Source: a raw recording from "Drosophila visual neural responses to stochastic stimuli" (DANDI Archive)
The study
Direction-selective T4 (light edges) and T5 (dark edges) cells compare signals from neighbouring points in space. T4 receives excitation from Mi1 and Tm3 and inhibition from Mi4 and the amacrine cell CT1. The authors altered ion channel expression in single cell types to ask how input timing relates to the speed tuning of motion detection.

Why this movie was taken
It is one of many recordings across genotypes, not chosen for what it shows. This living female fly overexpresses the potassium channel slowpoke in Mi1; the imaged cells are T4 and T5 in the optic lobe, expressing GCaMP6f (brighter when calcium rises). Left: fluorescence, fixed contrast. Right: dF/F against each pixel's 25th percentile in this clip, black -38.0% to white +375.4%. The clip covers 0 to 59.69 s: 195 frames, each averaging 4 raw frames (about 0.31 s), assuming 13 Hz (the header also says 3 Hz, taken as an error). The session included random gratings, but stimulus timing and content here are not stored. No scale; orientation uncertain. Frames appear already motion-corrected: black margins, jumps and edge artefacts are possible. Horizontal stripes or uniform flicker are probably stray stimulus light. Bleaching is uncorrected.

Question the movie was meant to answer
Where and when, if at all, does calcium change in T4 and T5 cells during visual stimulation in this genotype?

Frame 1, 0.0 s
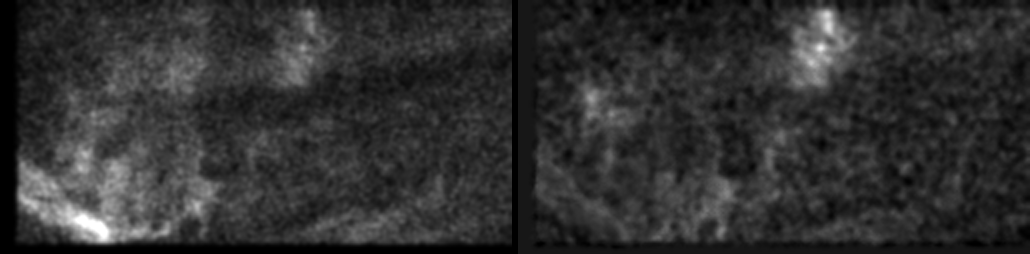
T4 and T5 cells turn local light changes into direction signals. From other work, T4 dendrites in medulla layer 10 combine fast excitation from Mi1 and Tm3 with inhibition from Mi4 and CT1, while T5 dendrites in the lobula do the equivalent for dark edges. Both send axons to the lobula plate, where four layers each carry one preferred direction. Because a T4 cell compares the timing of neighbouring inputs, extra slowpoke, a calcium-activated potassium channel, in Mi1 probably shortens that neuron's depolarisation and could shift T4's speed tuning. T5 does not depend on Mi1 in the same way.

At the start, some of these neurites already hold raised calcium. One compact cluster stands well above its own quiet level, with brighter spots inside it that may be individual terminals or dendritic tufts, and a weaker patch is active in the neuropil on the other side of the dark gap. Most remaining tissue is near baseline. The brightest band, along the neuropil margin, shows little dF/F, so it more likely reflects dense processes or high resting GCaMP6f than activity. Such local activity fits a stimulus reaching only some receptive fields, but spontaneous firing is equally possible, and this frame alone cannot identify the neuropil or separate T4 from T5.

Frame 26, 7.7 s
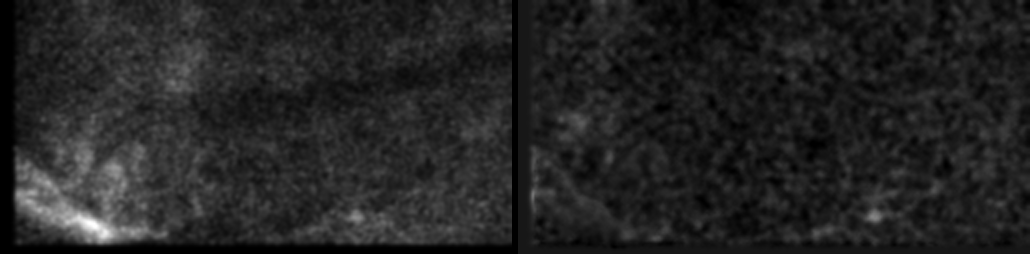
The T4/T5 neurites that began with high calcium fall quiet quickly: the strongest cluster halves within 0.3 s, is near its own baseline by 0.6 s and stays there through 7.7 s. That decline is about as fast as GCaMP6f allows, so it fits input that has already stopped and calcium being pumped out, as when an edge leaves these cells' receptive fields or the stimulus ends. The weaker patches fade more slowly, one near the lower neuropil lingering until about 2.5 s, so the processes do not all switch off together.

One compact spot along the lower margin, barely raised at first, is bright from 0.3 to 3.7 s, declines slowly to a minimum near 7 s and has about doubled again by 7.7 s. It is probably a single bouton or neurite with sustained or repeated activity, though a small focus shift could bring it into view. The bright margin band persists with little dF/F, supporting high resting fluorescence. Without stimulus timing, none of this can be assigned to Mi1 slowpoke.

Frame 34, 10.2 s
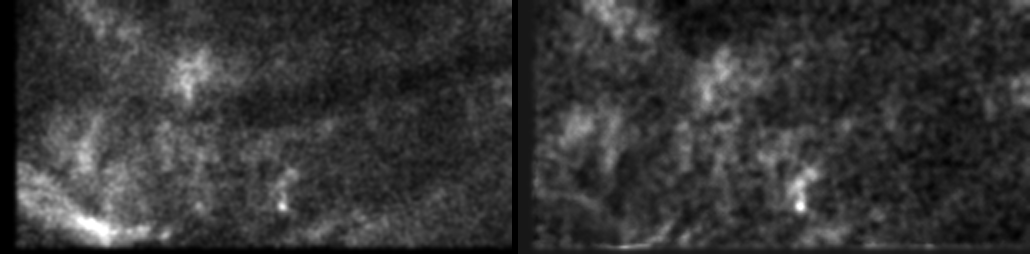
T4 and T5 processes are recruited together after the quiet stretch, the broadest rise in calcium so far. Until 8.9 s only the small bouton-like spot at the lower margin stands out clearly. A faint strip of neuropil rises at 9.2 s; by 9.8 s separate patches on both sides of the dark gap are active, and most are stronger at 10.2 s. The strongest is a short process ending in a bright knob, probably one neurite with a terminal or varicosity. GCaMP6f rises faster than this, so continued growth suggests sustained or successive input rather than one brief pulse. A moving grating crossing many receptive fields would do this. In recordings from two control flies calcium also starts to rise at about 9 s after a similar quiet period, so a shared stimulus onset is a better explanation than a spontaneous burst, although the stimulus itself is not stored.

The margin spot fades as the others rise. Its cell may prefer another direction, or it may have slipped out of focus: thin dF/F edges along the margin band point to some tissue movement. Movement alone explains the scattered patches less well.

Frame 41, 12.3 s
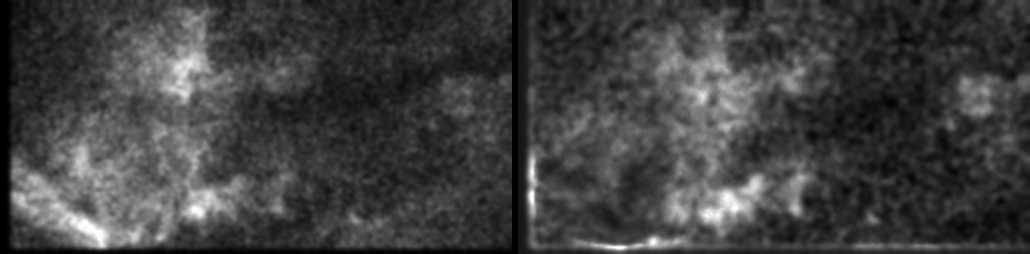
T4 and T5 processes are now active in turn rather than as one burst, with different neurites rising and falling on their own schedules. The short knobbed process holds its calcium to 10.5 s, weakens by 10.8 s, is near baseline at 11.1 s and is active again at 11.7 s. A patch across the field, with a slightly darker centre, switches on at 10.8 s and stays up. The group near the margin band peaks around 11.7 s and then declines, while the cluster above the dark gap dims, then strengthens and spreads from 12.0 s. By 12.3 s a dense group beside the knobbed process has risen within about one frame, probably several neighbouring terminals or dendrites.

Staggered, partly repeating activity would fit light and dark edges crossing different receptive fields, or a changing motion direction, but spontaneous activity remains possible. The margin band also shifts by 12.3 s, so focus change may contribute; it explains opposite changes in separate patches less easily. Mi1 slowpoke's effect still cannot be judged.

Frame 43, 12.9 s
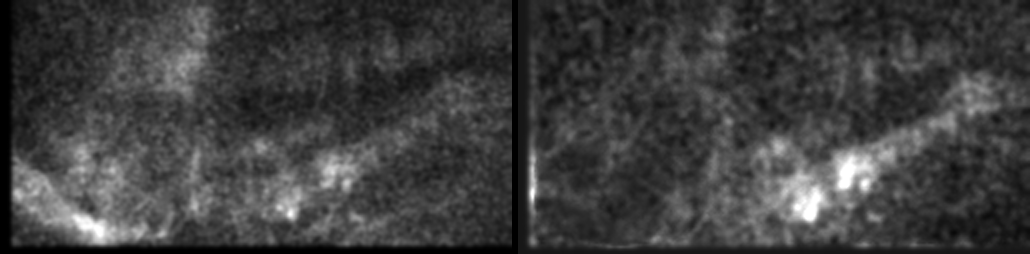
T4 and T5 processes now carry a calcium rise that passes from one neighbour to the next along a strip of neuropil. The dense group active at 12.3 s falls to less than half by 12.9 s, while the adjacent knobbed process jumps to its strongest level at 12.6 s. By 12.9 s a second focus further along has switched on, while the first remains strong near its lower end. Because neighbouring columns view neighbouring points in space, this order would fit an edge crossing successive receptive fields.

Also by 12.9 s, a narrow, weaker band connects these foci to the patch across the field. It rises within about one frame, ahead of the strong peak, so some cells further along may be recruited early while the main peak still moves in steps. The strip could be one direction-tuned lobula plate layer, though its identity is a guess. The cluster above the dark gap meanwhile falls well below its 12.0 s level, perhaps because its cells have lost their preferred stimulus.

The margin band holds roughly still between 12.6 and 12.9 s, so sideways drift explains little, but a focus change could contribute to the band's sudden appearance.

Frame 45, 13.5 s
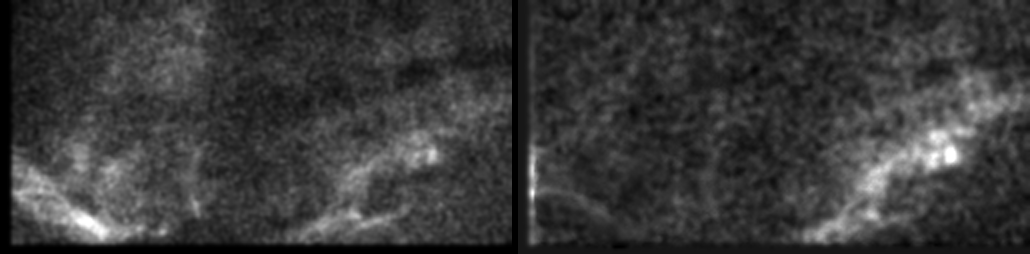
T4 and T5 calcium keeps its peak moving along the same strip, away from the lower margin. The knobbed focus drops to less than half by 13.2 s and is weak by 13.5 s, while the next focus enlarges and peaks at 13.2 s; by 13.5 s that one is dimming and small bright spots, perhaps terminals, stand out further along. Each place stays high for a little under a second and hands over to its neighbour at a nearly even pace. This one-way order fits an edge crossing successive columns, with GCaMP6f decaying behind it.

A thin, branching process appears below the strip by 13.2 s, directly beneath the active stretch. It is probably neurites or axons belonging to the same cells and sharing their calcium, though fine processes may also have entered the imaging plane. The margin band stays almost in place and keeps its outline while the peak advances, so sideways movement cannot make this order and a change of plane is at most a minor part of it.

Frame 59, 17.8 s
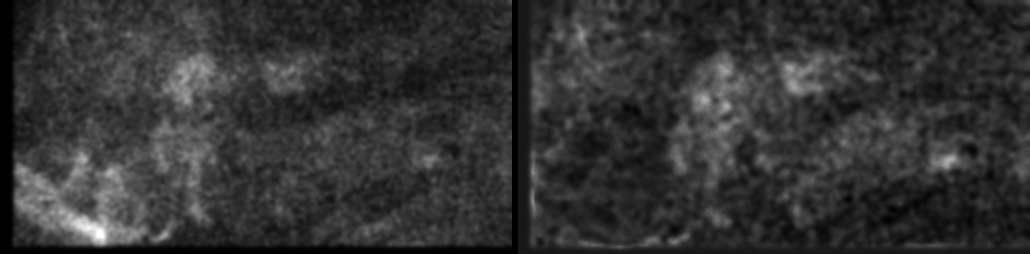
T4 and T5 calcium finishes its passage along the strip, then a weaker, differently placed response builds. The peak moves to the strip's far end by 14.2 s, where it fills a branched process, and only a remnant at the field edge is left by 15.1 s. The whole passage takes about 2 s at a nearly constant pace, which strengthens the case for neighbouring columns being recruited in succession, as by a passing edge. Without a scale the pace cannot be turned into a speed.

From 15.4 to 16.0 s weak calcium returns in a slanting process at the strip's near part. From 16.3 s, processes across the dark gap also rise, and by 17.8 s two patches and a column-like stretch there are clearly active, probably a population with other receptive fields or preferred directions. Within the strip, a small focus near the earlier bright spots is active at 16.3 to 16.9 s and again at 17.8 s, but not at 17.2 s, when the lower focus is stronger. Such alternation could reflect successive grating edges, but two repeats cannot establish a rhythm. Faint dF/F lines at the lower edge suggest some residual movement.

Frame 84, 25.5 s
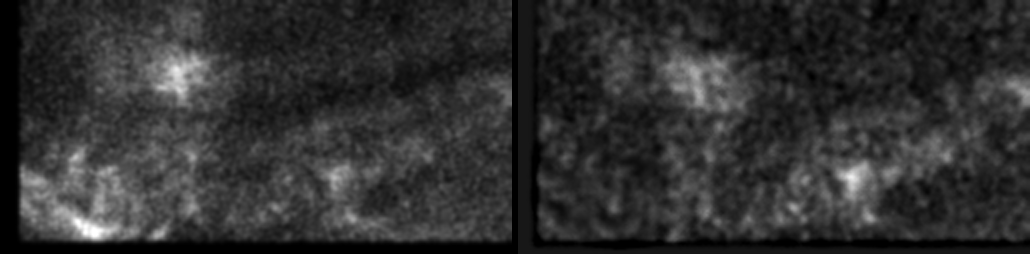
T4 and T5 activity narrows to one sustained cluster, then a new passage starts along the strip. The upper cluster and the column-like stretch below it stay active from 17.8 to 21.5 s, while the neighbouring patch is lost by 20.3 s and the strip fades by 21.5 s. GCaMP6f would decay well within that time, so the cluster's cells probably receive continued or repeated input, as from a grating moving in their preferred direction; tonic spontaneous activity is also possible. The cluster falls to about half by 23.1 s and has recovered by 24.0 s.

At 24.3 s processes beside the margin band become strongly active. Calcium then passes to foci at the strip's near end at 24.6 s, spreads along its first stretch by 25.2 s and stands further along at 25.5 s, when the processes beside the margin band are back near baseline. This repeats the direction seen from 12.3 to 14.2 s and starts nearer the margin band, as if an edge reached the first columns there and moved on. The margin band shifts a few pixels as the passage begins, far less than the calcium peak travels, so movement does not explain the order.

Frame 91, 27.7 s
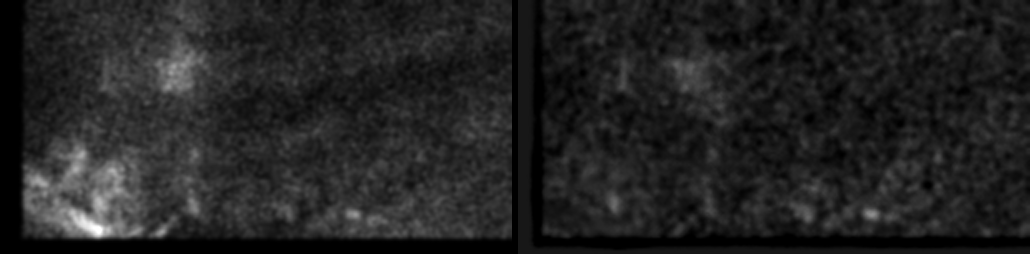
T4 and T5 processes along the strip complete the passage that began beside the margin band at 24.3 s, in the same direction as at 12.3 to 14.2 s and at nearly the same pace. At 25.8 s the peak is in the far half of the strip; by 26.2 s it lies close to the field edge, by 26.5 s it is fading there, and by 27.1 s the strip is near baseline. The peak covers the strip in about 1.8 s both times, and each place stays high for about 0.9 s. The margin band holds almost still from 25.8 to 26.5 s, so focus change explains little. A repeated order at a repeated pace strengthens the case for an edge crossing neighbouring columns at similar speed.

The upper cluster instead declines gradually and is weak by 27.7 s, too slow for GCaMP6f decay alone, so its input probably dwindles rather than stops. The thin process beside it and the small marginal spots at 27.7 s coincide with a slight field shift and may not be new activity.

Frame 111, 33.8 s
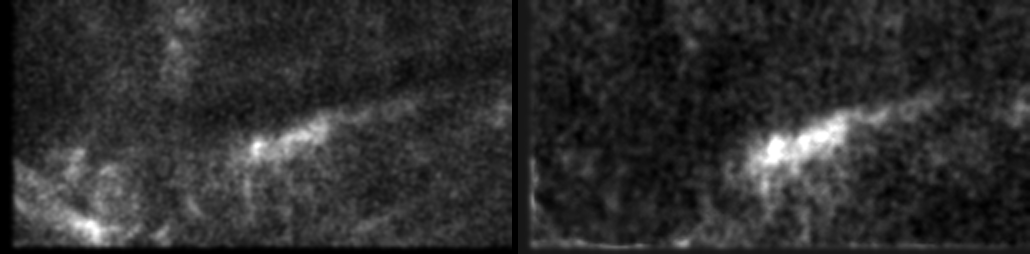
T4 and T5 neurites go through more than four quiet seconds and then carry a new passage, now running toward the margin band. The upper cluster is near baseline by 29.8 s, and up to 31.7 s little but one spot at the lower margin stays raised. That spot keeps its place for four seconds, so it is probably a real varicosity or terminal, though its changing shape suggests slight focus shifts.

At 32.6 s calcium rises at the far field edge; by 32.9 s a broad patch with a darker centre is active there, together with a slanting process at the lower margin. At 33.2 s a band bordering the dark gap lights up in its far half, and by 33.8 s the peak has moved to its middle stretch, with fine processes running down from it, perhaps neurites of the same cells.

This order is opposite to the earlier passages, and the active band lies parallel to the strip but nearer the dark gap, while the strip itself responds only weakly. In other work, T4/T5 subtypes with opposite preferred directions end in adjacent lobula plate layers (PMC7069908), so this is probably a neighbouring layer driven by the reverse motion. The field also shifts slightly at 32.9 s, but steady advance over several frames is hard to explain by focus alone.

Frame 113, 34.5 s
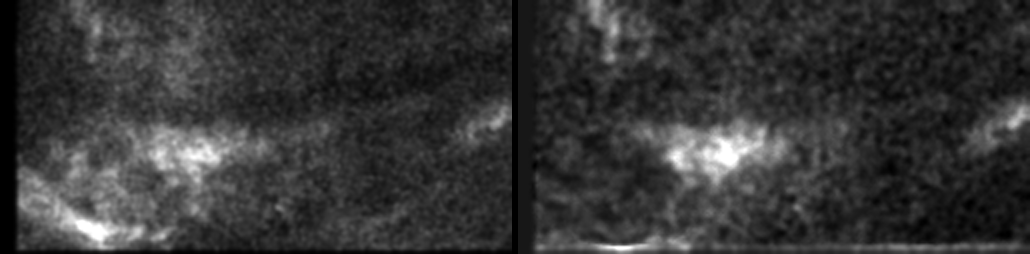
T4 and T5 calcium keeps travelling along the band bordering the dark gap, with recruitment passing toward the margin band. At 33.8 s the band's middle stretch is strongest; by 34.2 s the activity extends into the adjoining processes on the margin side, and by 34.5 s these form a broad active cluster while the far stretch has faded to near baseline. The peak advances at an even pace and the margin band holds almost still, so sideways drift cannot explain this order, although a small depth change remains possible.

As the first group's tail fades, a second focus grows at the opposite field edge. It lies at the far end of the strip rather than on the band, so it is probably a different layer or population responding there, not a second edge following along the band. A thin process across the dark gap also strengthens by 34.5 s, probably another group of neurites driven in parallel. Whether these are T4 or T5, and how Mi1 slowpoke affects them, remains unresolved.

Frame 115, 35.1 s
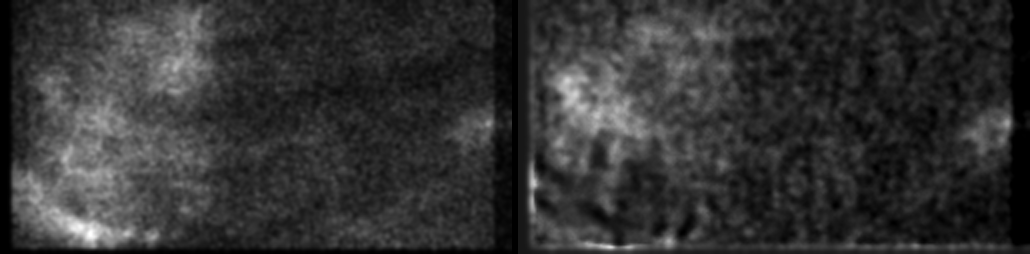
T4 and T5 recruitment keeps moving along the band, past the previous cluster toward the near field edge. The broad cluster falls to about half at 34.8 s and to a quarter by 35.1 s, a decline GCaMP6f can follow, while a smaller focus further along is strongest at 34.8 s; by 35.1 s activity spreads over the processes beyond it. This continues the earlier order at the same pace, as expected if an edge reaches successive receptive fields; the whole passage takes a little over 2 s.

As the peak reaches this end, a diffuse column-like stretch and the upper cluster rise across the gap, and the thin process there is lost. Cells there may view the same part of the visual field, but some of this exchange may be different neurites entering the plane, because the field shifts clearly sideways at 34.8 to 35.1 s and leaves dark dF/F streaks near the margin band.

The focus at the opposite edge strengthens at 34.8 s and then weakens without advancing inward.

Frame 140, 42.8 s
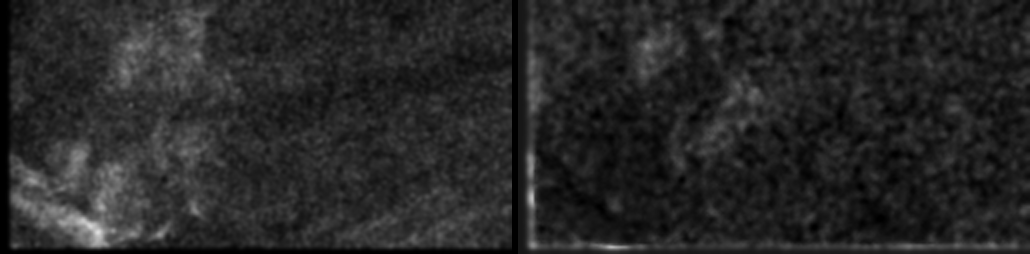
T4 and T5 cells drop out of their broad response, and activity then settles into a weaker, slower sequence beside the site of the earlier upper cluster. The processes active at 35.1 s are near baseline by 36.3 s, long enough for GCaMP6f to decay, although dF/F streaks beside the margin band show that the tissue is still moving.

A side group on the margin-band side of the old cluster strengthens by 37.5 s and peaks near 38 s, while the old cluster's own site stays low. By 38.8 s an adjacent focus joins the side group, and at 40.3 s the old cluster's site briefly shares the activity. A slanting process below is faint at 41.5 s and clearer at 42.8 s, when the side group is also modestly active. The margin band moves little from 37.5 to 39 s and by a few pixels afterwards, so much of this is probably calcium. Neighbouring receptive fields may be driven in turn, but the overlap and weak signals do not establish a travelling edge.

The far-edge focus, at the strip's end, lasts to about 38.8 s, suggesting sustained or repeated input, then fades by 41.5 s.

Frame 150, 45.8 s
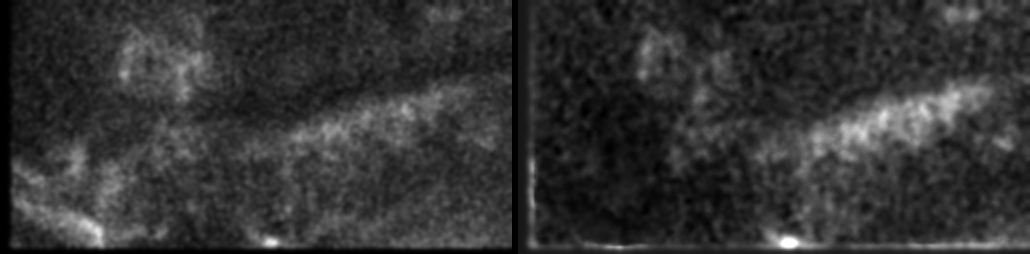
T4 and T5 neurites along the band bordering the dark gap are again recruited one after another from the far field edge toward the margin band, as at 32.6 to 35.1 s. Activity appears at the field edge at 44.9 s, spreads inward at 45.2 s and fills the middle stretch strongly by 45.8 s, when the edge end has already weakened. The margin band is nearly steady, so sideways drift explains little. The repeated order strengthens the case for an edge crossing neighbouring receptive fields, though depth change could contribute and the stimulus is unknown.

Before this, the side group across the dark gap and the slanting process below it hold modest calcium for about two seconds, probably from continued or repeated input. The old cluster's site and the column-like stretch peak around 45.2 s and then decline as the band strengthens, suggesting that separate groups follow different timing. A compact varicosity-like spot at the lower border is bright by 45.8 s, but slight movement there could have brought it into view.

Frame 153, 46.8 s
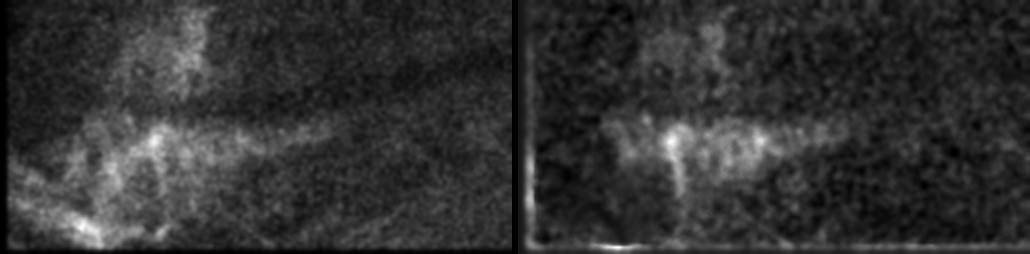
T4 and T5 neurites along the band bordering the dark gap complete the handover begun at 44.9 s, passing calcium from the middle stretch toward the margin band within about one second. Two dense foci dominate the inner stretch at 46.2 s; by 46.5 s the strongest foci lie closer to the margin band. At 46.8 s the peak has reached a junction with a fine descending process, probably a neurite, with weaker activity beyond it. The stretches behind fade over two to three frames, about as GCaMP6f would after input moves on. This is the clearest stepwise passage so far and repeats the 33.8 to 35.1 s order, which best fits an edge crossing neighbouring receptive fields, though the stimulus is unknown.

The lower-border spot disappears as the fine process appears at 46.5 s, and the upper cluster's resting outline changes too, so a depth shift probably contributes to the last steps. It explains the earlier advance less well.

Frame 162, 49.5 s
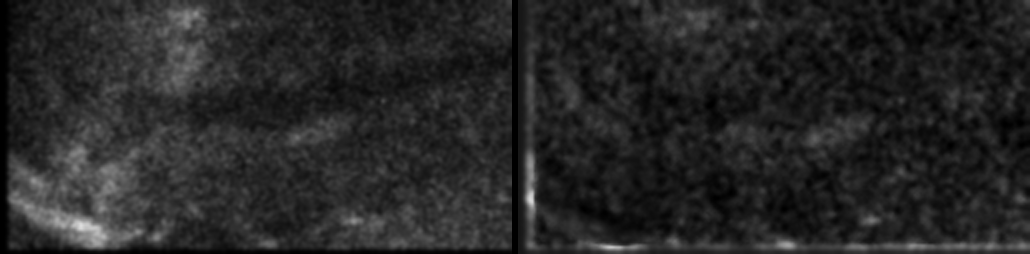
T4 and T5 recruitment runs past the end of the band toward the near field edge, and then the whole population falls nearly quiet. By 47.4 s the band, including its bright junction, has largely faded, while patches beyond it are active. This is the same late step seen at 35.1 s, and its recurrence suggests that an edge is reaching the next receptive fields. Those patches weaken from 47.7 s, leaving a modest remnant at 48.6 s.

The upper cluster's site and the tissue above it rise as the band falls, peaking at 47.1 to 47.4 s; by 47.7 s activity concentrates at the cluster's lower end, and it is near baseline by 49.2 s. The same site rose at 34.8 to 35.1 s, at the same point of the previous passage, so these cells may view the part of the visual field that the edge reaches at the end of the band. Some handover may reflect depth change, since the fine descending process largely disappears and the field shifts slightly at 47.7 s.

A weak focus in the band's middle stretch lasts from 48.6 to 49.5 s without advancing, suggesting low sustained input rather than a new passage.

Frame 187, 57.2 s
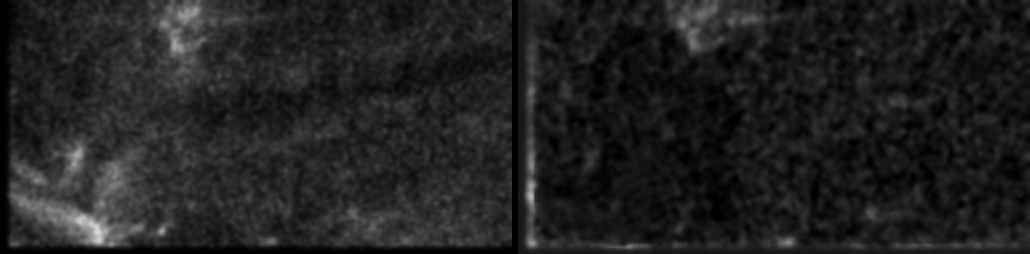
T4 and T5 cells stay mostly quiet for about five seconds, a lull comparable with the first quiet period though shorter, and then one small group at the upper field edge builds calcium. The weak focus on the band is nearly gone by 50.8 s, and little rises clearly through 53.5 s. The GCaMP6f signal settling near baseline suggests that these cells receive little effective input, as during a pause, a static pattern or motion poorly matched to their tuning, though transients shorter than a frame could have been missed.

The upper-edge group appears weakly at 54.5 to 54.8 s and about doubles by 57.2 s. It lies beyond the site of the earlier upper cluster, which stays at or slightly below baseline throughout, so this is a different group of neurites. Its rise is much slower than GCaMP6f's own, so its input probably grows or repeats. By 57.2 s it shows a fine mesh and a thin side process, but the resting outlines there and beside the margin band sharpen too, so a depth change may contribute. A slanting process at the lower margin is raised from about 54.5 to 55.4 s. The band's middle and far parts are faintly active between 54.5 and 56.6 s, but no passage follows, unlike at 32.6 and 44.9 s.

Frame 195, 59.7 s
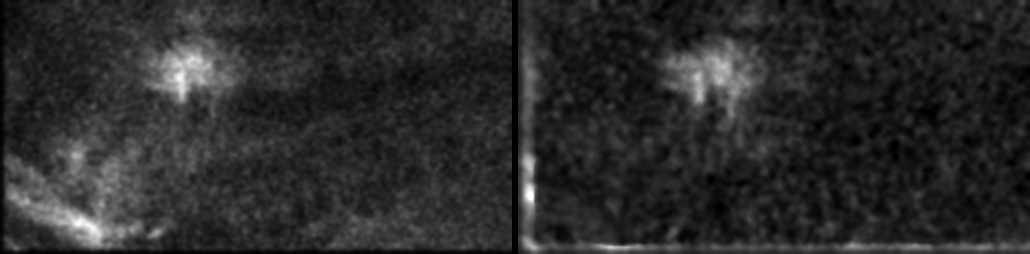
T4 and T5 activity moves back to a site used earlier as the clip ends. The small upper-edge group holds its calcium to 58.2 s and is near baseline by 58.8 s. A focus across the dark gap is faint at 57.8 s, switches on clearly at 58.5 s and peaks at 58.8 s. The upper cluster's old site, active for most of 16 to 28 s, rises sharply at 58.8 s; by 59.4 s the gap focus has largely faded while the cluster forms a dense group that persists to 59.7 s. Two thin downward branches look like neurites leaving a tangle of terminals or dendrites. This order could reflect an edge reaching neighbouring receptive fields, or two populations responding with different delays.

The field shifts a little around 58.2 s, so the first exchange may include a change of plane. The later handover is more likely real calcium activity.

Across the clip, calcium changes are local, repeated and several times clearly sequential, in opposite orders along two parallel bands. Two control flies also become active at about 58 to 59 s, which points to a shared stimulus. How Mi1 slowpoke affects speed tuning still cannot be judged, because the stimulus speed is unknown and the flies' imaging planes are not matched.

